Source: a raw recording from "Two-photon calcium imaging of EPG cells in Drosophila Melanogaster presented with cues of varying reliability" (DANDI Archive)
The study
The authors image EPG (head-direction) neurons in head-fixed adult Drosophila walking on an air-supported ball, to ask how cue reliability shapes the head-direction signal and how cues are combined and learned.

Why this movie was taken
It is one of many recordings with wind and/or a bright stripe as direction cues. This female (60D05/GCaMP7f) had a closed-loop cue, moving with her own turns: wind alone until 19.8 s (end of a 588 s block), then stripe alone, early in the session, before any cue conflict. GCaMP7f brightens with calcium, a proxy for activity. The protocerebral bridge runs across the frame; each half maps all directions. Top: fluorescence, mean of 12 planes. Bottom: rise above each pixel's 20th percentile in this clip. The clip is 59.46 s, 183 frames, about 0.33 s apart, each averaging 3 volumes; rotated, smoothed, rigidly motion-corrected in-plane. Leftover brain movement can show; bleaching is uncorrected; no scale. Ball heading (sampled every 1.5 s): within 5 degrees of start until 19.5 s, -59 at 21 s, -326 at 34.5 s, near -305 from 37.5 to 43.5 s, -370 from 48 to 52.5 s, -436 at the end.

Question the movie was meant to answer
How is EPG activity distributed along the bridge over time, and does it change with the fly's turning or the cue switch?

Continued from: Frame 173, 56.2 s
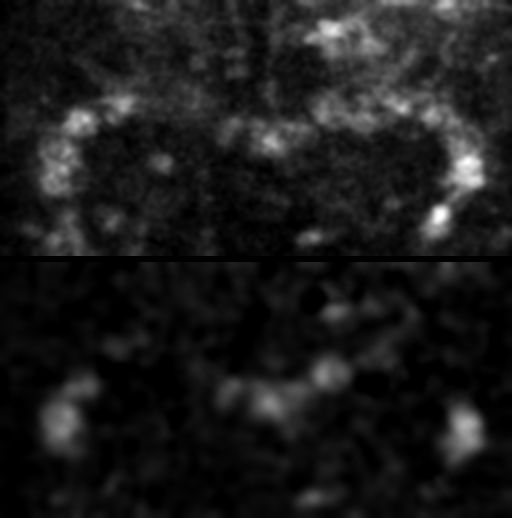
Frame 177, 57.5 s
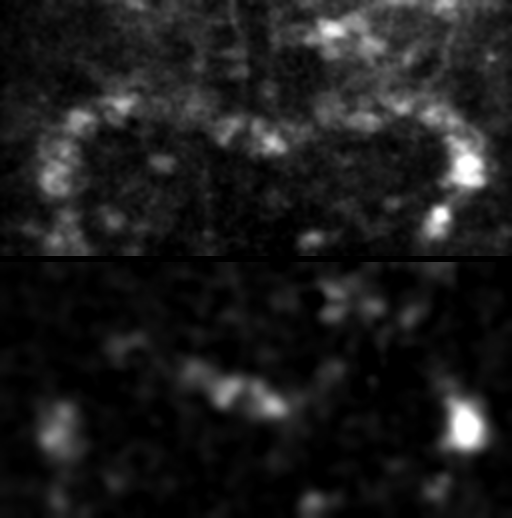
The compass slips back and rebuilds a strong bump near its wind-period site. At 56.5 s EPG calcium is low and spread over the old lateral peak, the opposite half's lateral glomeruli, and sites around the midline, as one broad bump straddling the wrap. The old peak recovers from 56.8 s, then surges at 57.2-57.5 s. The opposite half's lateral end is brightest at 56.8 s and remains clearly active at 57.5 s, while its inner neighbour fades almost completely.

The return is ordered. The formerly strong half's medial glomerulus fades while activity strengthens at the midline and extends into the opposite half's medial glomeruli, so both copies run back along the bridge by about 60 degrees. This is rotation of one bump, with its wrapped end still lit at the opposite lateral end, more than a contest between distant sites. The bump is not yet fully back at the wind position.

Heading reaches -436 degrees by 57 s, so the bump retreats with no recorded turn back. A brief turn between samples is possible, but the bump probably slipped, drawn back by the stripe or by a still-favoured direction as its drive surged.

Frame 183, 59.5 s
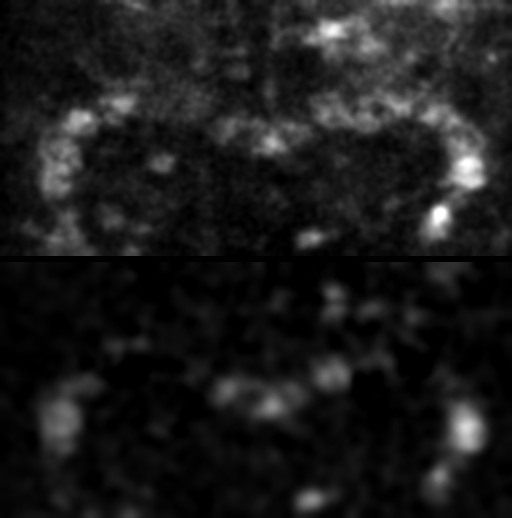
The compass finishes rebuilding its wind-period bump, then starts to rotate away from it again. By 57.8 s the opposite half's lateral glomeruli have nearly fallen silent, and EPG calcium at the lateral peak stays very strong through 58.5 s, spreading to its neighbour toward the midline as the second copy extends outward. Strong drive and broad inhibition probably keep the bump compact here.

From 58.8 s the peak weakens. The opposite half's lateral glomeruli return, and by 59.5 s the second copy has lost its outer part, spans the midline and lights a medial glomerulus in the formerly strong half. These sites adjoin one another on the ring, so they form one bump straddling the wrap, shifted by nearly 60 degrees since 58.8 s in the direction of the earlier turn-linked shifts.

The bump ends roughly 90-100 degrees from its wind position, close to the 76 degrees by which the fly's last recorded heading differs from its start. Heading is -436 degrees at both 57 and 58.5 s, however, so the late rotation follows no recorded turn. The bump may be catching up with the turn made before 57 s, or a new turn may follow the last sample. The clip ends before it settles.

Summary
EPG neurons form the fly's compass. Recurrent excitation and broad inhibition are known from other work to keep one group active, seen in the bridge as two copies about half a bridge apart (PMC9477501). Turning signals move this bump, and cues anchor it.

In wind, with steady heading (0-19.8 s), the main copy stayed near the lateral end of one half, with a weaker partner in the opposite half's medial glomeruli. Its strength rose and fell (lows at 6.5-7.2 and 15.0 s) while its position held, and overall bridge activity ran down to about a quarter. After the stripe replaced wind, the bump surged and shifted by about 70 degrees of the ring at 21.2 s, then slipped back while the fly kept turning. At 33.0 s it relocated to the opposite half's lateral glomeruli and the first half's medial ones. It held there until about 45 s, advanced at 45-46 s and returned to its wind-period site by 51.0 s. Old and rival sites competed at 53.6-54.6 s. One bump then rotated forward at 56.2 s, back by 58 s, and forward again at 59.5 s.

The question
The movie answers partly. Activity forms two roughly matched patches, uneven in strength, which hold during steady heading and move when the fly turns, always the same way along the bridge for this turning direction. Shift and turn agreed in size at 21 s (about 70 and 55 degrees), 44-46 s (about 60 and 61) and 56 s (about 80 and 64). Elsewhere tracking failed: the bump stayed near its wind site while the fly turned about 100 degrees from 22.5 to 31.5 s, then crossed about half the ring in a fast turn of 139 degrees. At 34-44 s heading was only 34-55 degrees from the start, yet the bump sat far from its wind site. The return at 47-49 s came with a 4 degree turn, restoring the original offset. Another fly of this dataset, turning almost continuously through the same switch, was tracked nearly one for one. The switch caused no immediate jump; the 21 s surge coincides with turning, so a cue effect cannot be separated. Heading every 1.5 s, no forward speed and one switch limit the answer.

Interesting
1. Bump strength changed without large changes of position (6.5, 15.0, 44.1-44.4 s), all while heading was steady or nearly so. Bump intensity is known to rise with turning speed (PMC5440168), and in another fly of this dataset the bump faded to a small fraction while heading stayed fixed for over 30 s. The slow decline in wind probably reflects standing, and its reversal later argues against bleaching as the main cause. The faster swings are unexplained. Test: correlate amplitude with forward and turning speed, with a calcium-insensitive reference.

2. Two directions nearly half a ring apart were active together at 32.7, 47.4-48.0 and 53.9-54.6 s, each time when the bump was weak. This could be competition under weak inhibition, or a fast move blurred by averaging and slow GCaMP7f decay; at 47.4 s the dark gap between the sites favours a handover. By contrast, the spread at 56.2 and 59.5 s is one bump straddling the wrap. Confidence is moderate. Test: image faster with a quicker sensor, and reduce inhibition from ring or Δ7 neurons.

3. A spot outside the bridge, below its midline region, brightens from about 22.5 s, fades by 36 s, and brightens again from 54 s. It does not follow the bump: it is bright with the bump at its wind site (25-32 s) and dim with it at the alternative site (36-46 s). It may follow true heading, being bright mainly at headings far from the start, or turning in general. Confidence is low, because focus could shift. Test: trace it in a high-resolution stack and compute its tuning across the session.

